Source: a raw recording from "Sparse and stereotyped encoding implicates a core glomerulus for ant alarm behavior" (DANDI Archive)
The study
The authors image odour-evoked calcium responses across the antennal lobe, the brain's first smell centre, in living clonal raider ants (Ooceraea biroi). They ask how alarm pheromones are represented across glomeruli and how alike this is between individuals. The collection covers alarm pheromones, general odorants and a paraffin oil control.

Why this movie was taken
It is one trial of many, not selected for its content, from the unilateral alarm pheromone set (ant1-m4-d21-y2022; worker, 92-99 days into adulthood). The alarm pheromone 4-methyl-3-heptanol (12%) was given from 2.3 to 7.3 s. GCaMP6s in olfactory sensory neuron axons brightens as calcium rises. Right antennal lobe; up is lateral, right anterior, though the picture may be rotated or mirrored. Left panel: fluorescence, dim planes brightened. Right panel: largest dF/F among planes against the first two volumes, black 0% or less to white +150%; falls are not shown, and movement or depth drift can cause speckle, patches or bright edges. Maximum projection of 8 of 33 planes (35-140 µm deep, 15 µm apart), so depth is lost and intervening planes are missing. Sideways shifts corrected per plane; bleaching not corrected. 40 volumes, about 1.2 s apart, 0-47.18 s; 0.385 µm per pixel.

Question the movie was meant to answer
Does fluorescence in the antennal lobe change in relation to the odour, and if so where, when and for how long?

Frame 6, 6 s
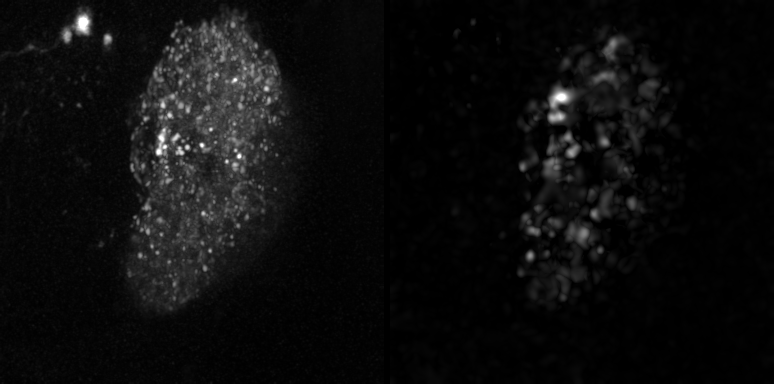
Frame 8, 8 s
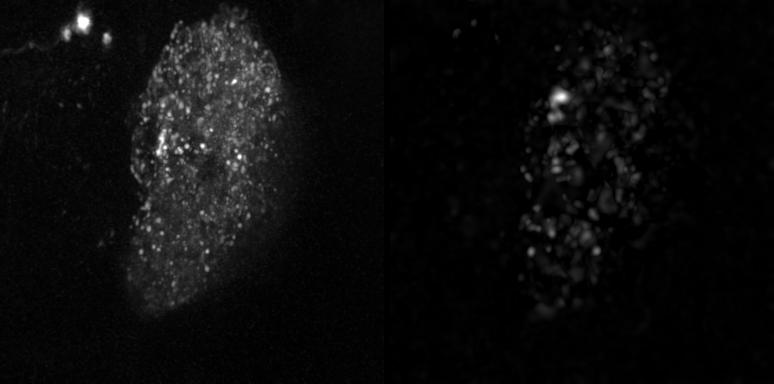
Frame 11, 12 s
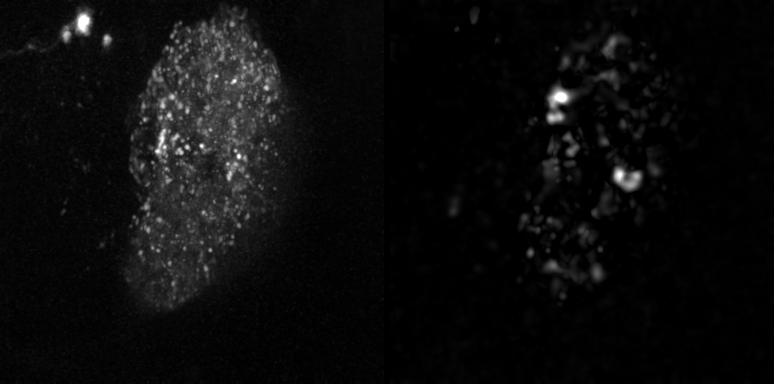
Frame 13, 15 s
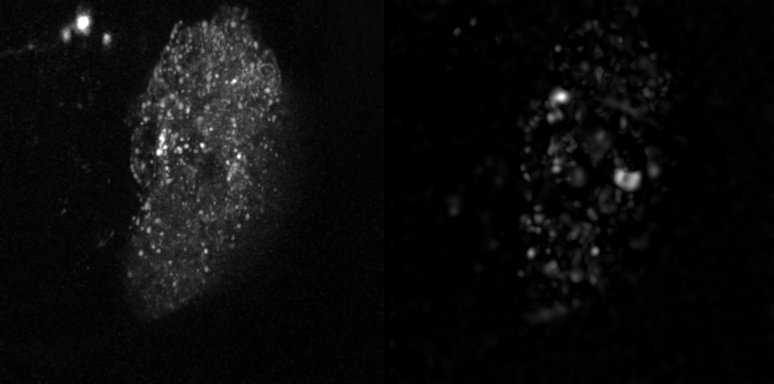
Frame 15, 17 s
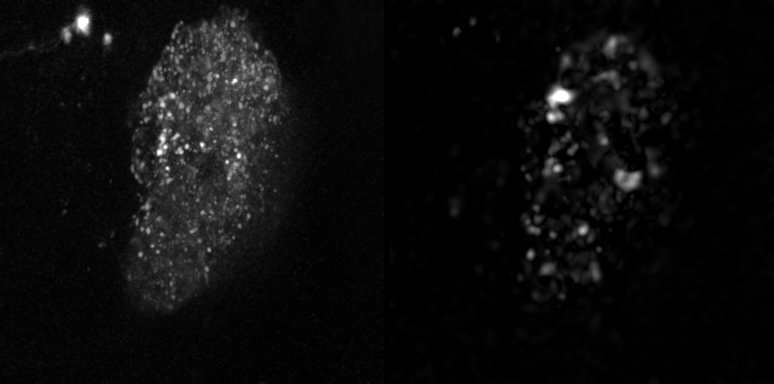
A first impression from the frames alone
Sensory axon terminals stay calcium-loaded for up to about 39 s after a 5 s alarm pheromone command. Seen: dF/F rises abruptly between 4.8 and 6 s, is still near the top of the scale at 16-21 s, strong at 30 and 36-41 s, and a weaker core sits in the same place at 46-47 s. Established: GCaMP6s decay is slow but normally takes seconds, not tens of seconds. Inference: lingering odour, persistent receptor or spike activity, or slow terminal calcium clearance may sustain it. The crescent falls to a remnant by about 30 s while this site is still strong. Unless residual odour favours one receptor, that hints at a glomerulus-specific time course. Depth drift and bleaching make the true decay curve uncertain.

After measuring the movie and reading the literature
Ant pheromone signal outlasts a five-second puff
One spot in an ant's smell centre lit up during a five-second puff of alarm scent and stayed bright until about 30 seconds, but most other responding spots in this and three other ants also faded slowly, and tissue movement blurs what comes later.

Two limits come first. The late part of the claim fails: the site drops to 23-26% at 34-35 s and 2% at 44.8 s, when 44 of 52 other local peaks match or exceed it. And the cause could not be tested, because there is no oil control, odour sensor or full stack, and no late frame matched the early tissue plane around the site.

What is seen is a genuine response. In ants whose olfactory axons carry a calcium sensor, this spot leaps from 29 to 144% between 4.8 and 6.0 s without a matching jump in the image. It recurs at the aligned position in 3 of 3 trials of this ant. From 6 to 30 s no other local peak equals it. Unclipped fluorescence over lobe brightness halves at 31.5 s. After falling, it returns to 80-124% at 36-41 s. Two image components explain 56% of the later variation and time alone 47%, so tissue movement is a large part of the shape. The projection, taking the largest rise among 8 of 33 planes, could create the late dips and rebounds, but is unlikely to create the repeated onset.

The site is not clearly special. Under one fixed rule, 16 of 19 onset-locked peaks in the five alarm-compound movies and 17 of 20 with isopropanol were still above half 12 s after offset. These come from four ants and are not independent glomeruli. In the main movie the site is the latest of 5 to halve on the right panel, which favours the first reader, but it ties with a neighbour on the left panel. In the repeat it halves at 24.2 s, before the crescent points at 38.7-44.8 s; on the left panel two of three points agree and one weak point does not.

Evidence against my own reading also stands. Drifting peaks give late half-decays too: 52 of 95 peaks that failed the onset rule in alarm-compound movies never halved. Three of four locked peaks in the repeat halved early, two of them outside the lobe. The isopropanol ant was younger and given 48% odour.

Lingering odour, slow sensor decay and continued firing would look alike. Moth work traced earlier sustained responses to odour in tubing, yet found residual activity with a cleaner device. The nearest paper opened, from the same laboratory, averages responses after valve closure and reports one slower decline for another odour; the source paper could not be read. Little is left as new beyond one measured decay in one ant.

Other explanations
1. Site-specific persistence (first reader). For: in the main movie the site has the latest right-panel half-decay of 5 onset-locked maxima (31.5 s against 23.0-30.2 s), is unmatched in brightness, and returns to 124% when a crescent point is at 12-18%. Against: on the left panel it ties with its neighbour (31.5 s); in the repeat it halves before the crescent points on the right panel (24.2 s against 38.7-44.8 s) and before two of three on the left (21.8 s against 30.2 and 33.9 s; the third, 8.5 s, rose only 19%). About 10%. 
2. Drift artefact. For: strong movement coupling; the half-decay measure does not by itself exclude drift, since 52 of 95 maxima that failed the onset rule in the alarm-compound movies and 4 of 15 with isopropanol never fell to half on the right panel. In other2, 34 of 35 such maxima rose early, by 2.4-3.6 s. Against for this site: abrupt onset without an image jump, same place in 3 of 3 trials. About 10% for the whole signal before 30 s; about 65% that most of the 42-47 s residue is drift. 
3. Lingering odour. For: slow fading across sites and odours; late onsets at some sites; reported tubing artefacts in moths. Against: timing differs between sites in one trial; 3 of 4 locked maxima in the repeat halve by 19.3 s on the right panel (two lie outside the lobe). Untested. 
4. Persistent firing or slow calcium clearance. Reported for moth neurons. Untested.

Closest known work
Nearest: PMC11265976 (opened, read in part): same line, method, 5 s pulses and 4-methyl-3-heptanol, post-offset peak window, one slower decline (3-hexanone, PG_b). Left as new: only a measured half-decay for one site in three trials of one ant, confounded by movement. PMC11449909 (opened, read in part): moth pheromone neurons; earlier sustained responses attributed to odour in tubing, yet some activity beyond 15 min with a cleaner device; spikes, other species. PMC5960692 (opened, read in part): Drosophila axon terminals show 'prolonged' responses outlasting a 10 s odour, most positive ones back to baseline within a 20 s recording. PMC2841603 (opened, read in part): Camponotus projection neurons, slow return over several seconds after 1 s odours.

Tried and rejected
Plane matching: no frame after 28 s passed the above-median test for the site. Similarity around the site to the first two frames falls to 0.61-0.79 after 14 s (0.83-0.92 at 2.4-3.6 s and lower), so the baseline is from a different tissue state. Regression slopes ran from -5.7 to -1.6% per s with the number of components, so no decay constant is quoted. Half-decay as a drift test: rejected, because drifting maxima also give late or no half-decay. Registration script failed, redone. An overflow made right-panel values in a check invalid for five movies; rerun in a check (the variance figures in a check use the left panel and stand). No paraffin oil movie was offered.
Projection, averaging or excerpting: the right panel takes the largest rise among 8 of 33 planes, 15 um apart, against only two baseline volumes. It can turn depth movement into false persistence or false loss, and hide falls. It is unlikely to have made the onset, which is abrupt, in place and repeated, but could have made the late dips, rebounds and the 42-47 s residue.

